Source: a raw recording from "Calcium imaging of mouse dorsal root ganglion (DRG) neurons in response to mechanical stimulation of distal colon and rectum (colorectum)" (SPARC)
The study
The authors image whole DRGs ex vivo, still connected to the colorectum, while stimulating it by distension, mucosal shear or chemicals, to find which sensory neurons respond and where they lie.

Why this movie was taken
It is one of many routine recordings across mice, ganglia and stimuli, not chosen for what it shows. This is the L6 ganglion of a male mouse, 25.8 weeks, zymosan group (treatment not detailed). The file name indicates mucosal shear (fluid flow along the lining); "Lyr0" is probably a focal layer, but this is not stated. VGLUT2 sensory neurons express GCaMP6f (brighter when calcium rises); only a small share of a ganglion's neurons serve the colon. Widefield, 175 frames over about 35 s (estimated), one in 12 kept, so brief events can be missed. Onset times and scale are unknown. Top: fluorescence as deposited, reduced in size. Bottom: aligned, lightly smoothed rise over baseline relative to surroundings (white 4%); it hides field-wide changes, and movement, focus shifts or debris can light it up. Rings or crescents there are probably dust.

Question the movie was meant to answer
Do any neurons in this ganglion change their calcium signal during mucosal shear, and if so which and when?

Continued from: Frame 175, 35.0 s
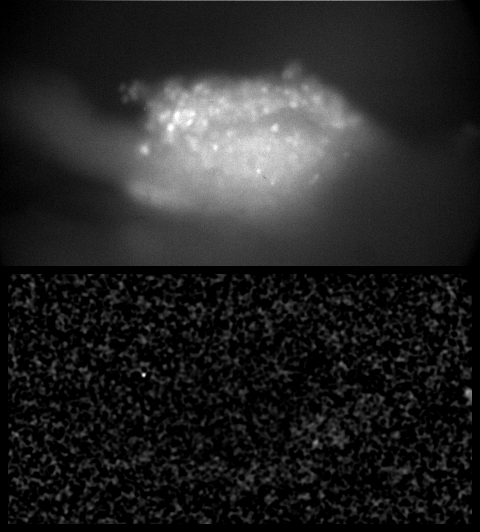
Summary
The L6 ganglion contains the cell bodies of sensory neurons, a few of which serve the colon. Force on a colonic ending triggers spikes. When these reach the soma, calcium enters and GCaMP6f brightens, until pumps and stores clear it. At first the ganglion was still and nearly quiet, apart from a deep patch near its lower margin that rose at 2.6-4.8 s. From about 5.4 s the ganglion began to rock, roughly once every 1.1 s as sampled, and stopped near 28.0 s. Within half a second of that start a large soma and two compact ones near the tapering end brightened, joined by a third compact one at 6.4 s. Relative to their surroundings they rose by about 6-10% and stayed up for some 20 s. A close neighbour of the large soma fired brief bursts. As the rocking ended, the compact cells lost most of their signal within about a second, followed by a slower tail; the large soma had begun to fade about 2 s earlier. A mid-ganglion cell flickered before, during and after this period, with a clear burst at 29.8-30.0 s. The deep patch rose again at about 16-17 s and faded by about 22 s.

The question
Yes, very probably. At least four neurons near the tapering end raised their calcium from about 6 to 28 s. Movement is not the likely cause: these sites stay raised when the rocking tissue returns to its resting position and focus, whereas the speck, the haze and the outside glow swing with it. The same sites rise over the same period in a second shear recording of this ganglion at another focal layer, although the companion only weakly there. They also rise during the steps of a probable distension recording. Afferents that respond to both stimuli would fit the muscular-mucosal class (PMC6513768). The shear times are not recorded, so the link rests on the rocking, which probably marks the flow. The mid-ganglion and lower-margin cells look independent of the stimulus. Other deep, brief or small responses could have been missed.

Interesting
1. The responders held their calcium for about 22 s with little overall decline, the deeper cell dipping and recovering. They look like slowly adapting afferents. I am fairly confident that they responded, less so of the firing pattern, because calcium plateaus blur spike rates. Aligning every frame to the shear record, keeping the full frame rate, and blocking nerve conduction would test both.

2. The ganglion rocked rhythmically only during the response. A pulsing pump, or colonic contraction pulling on the nerve, could cause this, and tugging might itself excite the neurons. Filming colon and ganglion together, with smooth flow, a muscle relaxant or firmer anchoring, would separate shear from tugging.

3. Three sites fired outside the common pattern: the mid-ganglion cell, the deep patch and the large soma's neighbour. Spontaneous firing, perhaps sensitised by zymosan, is possible but untested. Longer unstimulated recordings in zymosan and saline mice would show whether such activity is more common after treatment.

